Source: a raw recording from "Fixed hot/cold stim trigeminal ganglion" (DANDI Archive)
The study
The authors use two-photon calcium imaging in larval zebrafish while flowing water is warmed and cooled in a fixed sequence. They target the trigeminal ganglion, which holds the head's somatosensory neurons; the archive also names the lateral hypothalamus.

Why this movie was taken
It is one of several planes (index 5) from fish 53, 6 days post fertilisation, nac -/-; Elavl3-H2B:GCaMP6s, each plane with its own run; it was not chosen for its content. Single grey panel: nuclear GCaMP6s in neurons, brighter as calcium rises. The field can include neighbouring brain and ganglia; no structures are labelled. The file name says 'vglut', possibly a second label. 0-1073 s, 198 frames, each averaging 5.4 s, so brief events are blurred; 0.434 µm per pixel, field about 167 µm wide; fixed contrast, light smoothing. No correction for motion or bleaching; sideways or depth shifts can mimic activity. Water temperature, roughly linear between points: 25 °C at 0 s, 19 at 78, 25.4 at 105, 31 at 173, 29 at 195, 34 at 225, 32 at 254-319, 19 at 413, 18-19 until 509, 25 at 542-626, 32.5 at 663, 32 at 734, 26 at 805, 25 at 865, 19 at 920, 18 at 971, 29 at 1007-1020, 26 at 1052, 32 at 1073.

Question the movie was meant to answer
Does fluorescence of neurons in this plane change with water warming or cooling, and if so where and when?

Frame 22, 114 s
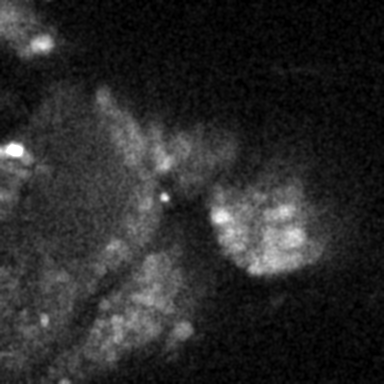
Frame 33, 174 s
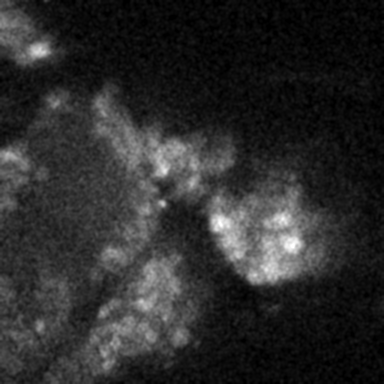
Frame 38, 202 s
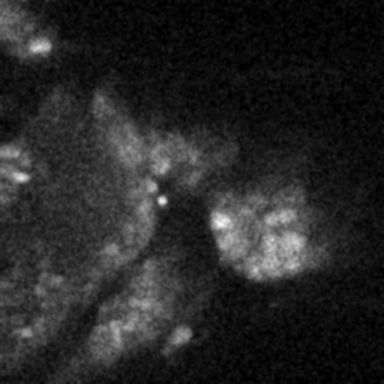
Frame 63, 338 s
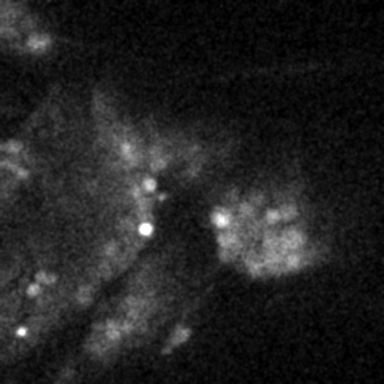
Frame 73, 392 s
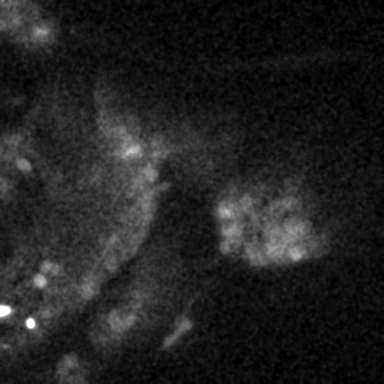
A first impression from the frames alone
History-dependent mild-temperature neuron: on at 25 °C after cold, dim at 25 °C after heat. Seen: it turns on at all three exits from cold (about 93, 512-523 and 980 s) and is bright through much of the steady 25 °C hold (545-610 s), yet it is not prominent at 25 °C at 0 s or at 817-855 s after warmth, and is brilliant again at 1057 s after a short 29 °C pulse. At 512-523 s and 980-986 s onset comes with little change of tissue outline. Inference: the cell may carry recent thermal history or relief from cold for tens of seconds, beyond what a skin thermometer would do. The archive names the lateral hypothalamus, but this cell's identity is unknown.

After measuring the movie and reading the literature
Neurons brighten as water warms out of cold
In one zebrafish larva, a spot of at least two brain nuclei lit up at all three warmings out of the cold and was dim when the water was slowly cooling through the same mild temperatures; whether earlier heat keeps it dim could not be settled, because the tissue had usually moved by then.

The claim that earlier heat keeps this cell dim could not be properly tested. The tissue slides by up to 17 pixels with temperature, probably changing depth. Of 24 dark frames at 22-27 °C after heat, only 5 have a bright frame that resembles them about as well as their own neighbours do, all from one cooling episode. One of three returns from heat was in fact bright, at 1051-1058 s.

What holds is narrower. A spot at the medial edge of fish 53, plane 5, brightens to 0.89-0.96 of the display range at 3 of 3 exits from cold and stays at 0.75-0.93 through most of the following 25 °C hold. During slow cooling at the start, at similar temperature, it is only 0.23, and 9 of 10 of those dark frames do have a matching bright one. The history before the movie is unknown, so this shows a dependence on direction or recent cold, not on earlier heat. On further warming the spot switches off near 27 °C, once with the tissue almost still.

The spot contains at least two touching nuclei whose balance changes through the movie. Two events do not fit a warming trigger: a rise to 0.53 in steady 18-19 °C water at 942-975 s and a brief one near 321 s at 31 °C.

A screen for the pattern found it in 1 of 4 other movies: one clear nucleus and one dim spot among 108 candidates in fish 98, none in fish 59 or two other planes of fish 53. A mirrored pattern gave no hits, and time-shifted ones at most 0.2 per movie. The fish 98 nucleus is 0.78-0.92 after cold and 0.20-0.22 at the start and at 810-840 s. It was found by search, its after-heat frames are almost never depth-matched (0-1 of 24), and it stays at 0.32 at 1051-1058 s, unlike fish 53.

Processing is an unlikely cause. Averaging 5.4 s, resizing and smoothing could merge touching nuclei, blur onsets and hide brief movement, and the 1051 s frame straddles the temperature minimum. Clipping hides peaks. None would create differences of threefold or more lasting tens of seconds, but a single plane cannot exclude depth change.

The mechanism is untested. Adaptation, warming rate with slow decay, and recent cold fit equally (R² 0.746, 0.746, 0.750). The bright hold warms slightly while the dim periods cool, so direction and history are confounded.

The nearest paper I opened shows adaptation-dependent heat responses in mouse spinal cells, with opposite sign; flies show rate coding. What remains new is this pattern in zebrafish nuclei, but the key zebrafish literature was unreachable and the record reports no results.

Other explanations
1. Nucleus partly out of plane when cooling from heat (about 0.25 for the after-heat dimness; about 0.1 for the start). For: 19 of 24 after-heat dark frames unmatched in fish 53 and 23-24 of 24 in fish 98; dy range about 17 px; two-nucleus blob. Against: 9 of 10 start frames and 5 after-heat frames matched, ganglion-only matches 20 of 24, nucleus still visible, depth-only R² 0.31.
2. Fixed 22-27 °C band tuning (about 0.05). Against: dim in band at matched depth at the start; R² 0.21. For: bright at 1051 s after a 29 °C pulse.
3. Current warming plus slow decay, no longer memory (about 0.35, included in the best explanation). For: R² 0.746; right ROI falls to 0.55-0.59 while cooling at 131-136 s and recovers to 0.88 at 142 s on rewarming; the bright hold warms slightly (25.1 to 25.6 °C) while the dim periods cool slightly. Against: needs about 40 s decay; bright for about 76 s at only +0.006 °C/s.
4. Memory of or relief from cold for up to about 110 s (about 0.2). For: it alone predicts the 1051 s response (0.87 vs about 0.5). Against: R² gain 0.004; fish 98 lacks that response; rise begins in steady cold.
5. Spontaneous or movement-linked activity (about 0.05 for the whole). Repeats at cold exits and rare shifted hits argue against; it may explain 942-975 and 321 s.
6. Processing: see full report; unlikely.

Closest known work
PMC8374708 (opened), mouse lamina I projection neurons: nearest. Same: responses to heating depend on the baseline/adaptation temperature. Differs: noxious heat, warmer baselines increase the response and baselines below 32 °C abolish it (opposite sign); mammal, spinal cord.
PMC10624821 (opened), Drosophila thermosensory projection neurons. Same: temperature change rather than absolute temperature. Differs: both directions drive transient ON responses; here tens of seconds after warming from cold, and off in heat.
What is left as new: this particular pattern in larval zebrafish nuclei, in two animals. Zebrafish heat-circuit and habenula/preoptic work is known to me only from memory; guessed ids PMC6078804, PMC10849091 and PMC6763370 were not in the open collection. All ten searches returned no zebrafish report of this pattern, which is weak evidence of novelty.

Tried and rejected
- Depth-only and band-only models: R² 0.31 and 0.21.
- The spot as one neuron: rejected by centroid and two-ROI measurement.
- Depth match after heat: attempted by whole field and by region; 5 of 24 by whole field, 0-1 of 24 in fish 98, so the after-heat claim was narrowed.
- Plane 3 medial cluster as replicate: 0.78 at 545-620 s vs 0.28 at 815-862 s, but bright in heat and follows depth.
- Plane 2 cluster: different timing, bright near 900 s during cooling.
- Separating rate, adaptation and cold memory by fit: impossible here.
- Screen controls: it recovers the main cell (2.02); mirrored pattern 0 hits in 5 movies; shifted-time hits 0-0.2 per movie.
- First montage black from a scaling error, redone.

